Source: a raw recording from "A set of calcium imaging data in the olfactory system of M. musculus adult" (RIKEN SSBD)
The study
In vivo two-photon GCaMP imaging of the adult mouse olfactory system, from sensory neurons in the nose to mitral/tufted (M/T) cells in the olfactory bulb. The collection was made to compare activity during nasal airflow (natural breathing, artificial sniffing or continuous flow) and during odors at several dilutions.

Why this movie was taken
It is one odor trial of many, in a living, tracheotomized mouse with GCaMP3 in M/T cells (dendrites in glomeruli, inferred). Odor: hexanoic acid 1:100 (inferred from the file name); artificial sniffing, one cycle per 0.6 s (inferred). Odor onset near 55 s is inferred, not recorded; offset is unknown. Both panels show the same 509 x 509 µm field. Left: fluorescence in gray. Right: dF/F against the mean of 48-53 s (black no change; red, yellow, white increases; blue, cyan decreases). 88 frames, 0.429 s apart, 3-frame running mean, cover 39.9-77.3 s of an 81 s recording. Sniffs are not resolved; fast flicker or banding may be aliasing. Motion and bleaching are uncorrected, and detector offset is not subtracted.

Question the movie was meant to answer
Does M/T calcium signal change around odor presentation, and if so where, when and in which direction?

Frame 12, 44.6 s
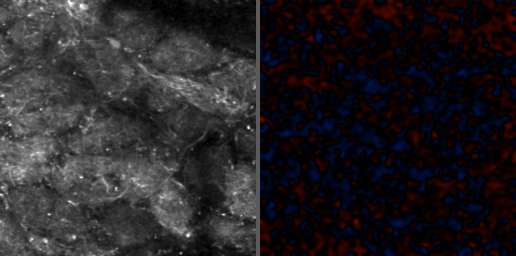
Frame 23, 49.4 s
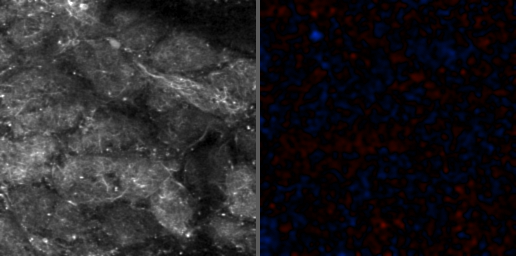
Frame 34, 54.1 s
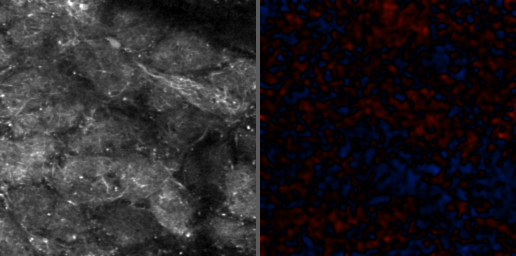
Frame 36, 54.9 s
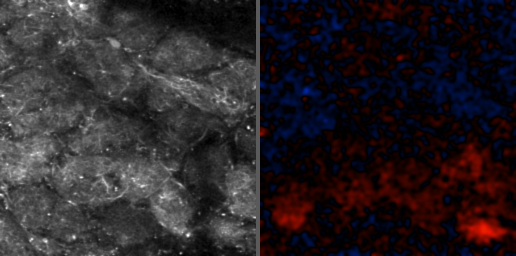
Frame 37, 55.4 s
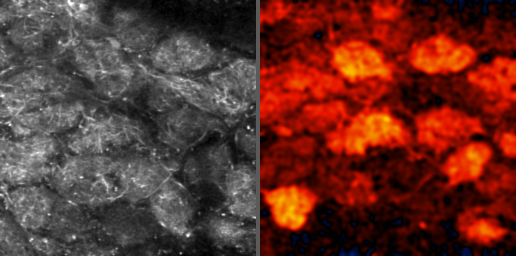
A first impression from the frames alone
Sites with visible airflow ripple before odor become off-responders afterwards. Seen: before odor, faint repeating rises recur over the bundle (near 40.3, 42.0, 43.8 and again 48.1 s) and the low-central glomerulus (near 41.2 and 42.5 s), and a dip at 53.7 s follows the bundle's fibres. During odor the low-central glomerulus and the bundle itself are weakly driven or suppressed. After 67.8 s both rise strongly, stay high to the end, and carry a ripple of about 1.5 s. Inference: the off-response may be an enlarged version of their own airflow-driven input, held down while odor was present. This bears directly on the study's airflow versus odor question, and the notes do not connect the pre-odor ripple with off-response identity. Only a few glomeruli are involved and the pre-odor ripple is near the noise.

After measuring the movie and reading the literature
Off-responding glomeruli mostly follow sniffs before odor
In one patch of one mouse's olfactory bulb, most glomeruli that stay bright after an odor ends were already pulsing with artificial sniffs beforehand, but only about half of the pulsing glomeruli show such an after-response, so the two are linked loosely and the cause is untested.

What speaks against the idea comes first. The test it needs, stopping airflow at odor end, cannot be run with these files. Only 14 of 26 region-trials with a clear pre-odor ripple have an off-response above 15%; ripple size does not rank off size over 21 regions (rho 0.34, p=0.13; 0.14 after merging neighbours); and ripple is stable over trials in which off size changes greatly. 'Held down during odor' fails: the ripple is larger during odor in 24 of 27 site-trials.

What holds is the ripple itself. Before odor, 3 of 3 trials of this field carry a sharp line near 0.66 Hz, where a 0.6 s sniff should alias, 4.1-7.7 times the neighbouring frequencies at the reader's sites. Its phase slides down the image as expected for 1.67 Hz sampled row by row, with the opposite sign to a true slow rhythm. It has glomerular outlines, and motion explains under 1% of it in the three sites tested. Averaging shrinks it about fivefold and cannot create it; the 1.5 s period is a sampling product. That it is mechanosensory, not odor trace in the air, is untested.

The bundle (+47 to +66%) and low-central glomerulus (+37 to +45%) stay above baseline after odor in 3 of 3 trials, but only the low-central site steps up at odor end each time. The bundle does so in 2 of 3, the tuft in none. Bundle and tuft were excited by odor, not suppressed.

The overlap is real but loose. 14 of 17 off region-trials lie at ripple sites, and only 3 of 37 non-ripple region-trials are off-responders. Top-ripple tiles are off-responding in 65% against 10% of cases, beyond a spatial shift null. Merged regions give exact p=0.017, though they were drawn after seeing the off map.

During odor the ripple comes earlier, by about 55-127 ms over plausible frequencies; afterwards its phase is nearer the pre-odor phase in 26 of 27 site-trials. It then scales with level, up where fluorescence stays high and down where it falls (r=0.89). Either a changed gain of airflow input or a tonic rise amplifying the ripple would do this; they are not separated.

Persistent off-responses in M/T glomeruli are known (PMC13066794), and glomerulus-specific airflow oscillation is credited to the likely, unread source paper. What may be new is only the loose overlap, in one field, one animal and one odor.

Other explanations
1) Post-odor excitation or disinhibition not carried by airflow; the ripple grows because a tonic rise raises neuronal or GCaMP3 gain. 35%. For: ripple follows level at all 9 sites, and the relation survives assumed detector offsets of 0.01 and 0.03 (r 0.91, 0.96). Against: right-edge site in movie 9 has unchanged level late in odor (+1%) but half the ripple, though odor and airflow inputs may interfere there. Not excluded.
2) Residual odorant or contaminated carrier air sampled each sniff. 20%. For: slow decay; PMC6597857 ascribes small post-odor transients to incomplete clearance. Against: most odor-driven glomeruli fall back within 1-2 s and off phase is nearer clean-air phase, 26 of 27. A pre-odor contaminant would give the same ripple and is not excluded.
3) Motion, vibration or banding: <3% as main cause.
4) Chance overlap of two sparse maps: few per cent within this field (merged p=0.017); open beyond it, as this is one field of one animal.

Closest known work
Nearest opened: PMC13066794, M/T glomerular dendrite imaging in mice; ON and OFF ensembles anticorrelated, OFF persistent. Same: long off-responses in a subset of M/T glomeruli. Differs: passages read do not relate OFF identity to airflow or sniff-locked baseline. Left as possibly new: only the loose overlap between pre-odor sniff-locked sites and off-sites, in one field.
PMC12506969 (opened in part): airflow processing in mouse bulb inhibitory network; cites Iwata 2017 and Wu 2017; no odor-off link in passages read.
PMC6597857 (opened): artificial inhalation; 9.5% of superficial tufted cells respond to clean air; no off versus clean-air comparison in passages read.
PMC3578271 (opened): juxtaglomerular OFF cells, rebound in 4 of 7 inhibited neurons; no airflow link in passages read; background spike rate overlaps between ON and INHIBITED cells.
PMC11908152 (opened): suppression across M/T glomeruli; no off-airflow link in passages read.
PMC6596515 (Wu 2017, id recalled from a reference list): not in the open collection. Patterson 2013 PNAS (odor afterimage): seen only as a reference in a check.

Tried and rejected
Motion: <1% of ripple variance. Real 0.66 Hz rhythm: wrong row-phase sign. Brightness confound: F0 vs off tile rho -0.01, partial ripple-off 0.26. Ripple predicting odor response: tile rho 0.01 onset, -0.16 late, n.s.. 'More ripple, larger off': not significant over regions and contradicted over trials. Ripple suppressed by odor: larger in 24 of 27. Exact phase return: depends on assumed frequency; for 0.660-0.666 Hz the off shift runs from +28 to -43 deg and the odor shift from -33 to -76 deg, so only the odor advance and the ordering are firm (ordering counted at 0.664 Hz). AC-level link due to the lower-right outlier: no, r=0.94 without it, but its points share sites and trials.
PROCESSING: the 3-frame mean shrinks the ripple and cannot create a narrow line with glomerular shape or row phase; sampling creates the apparent 1.5 s period. Display gamma was inverted; unknown detector offset biases dF/F but not the times.

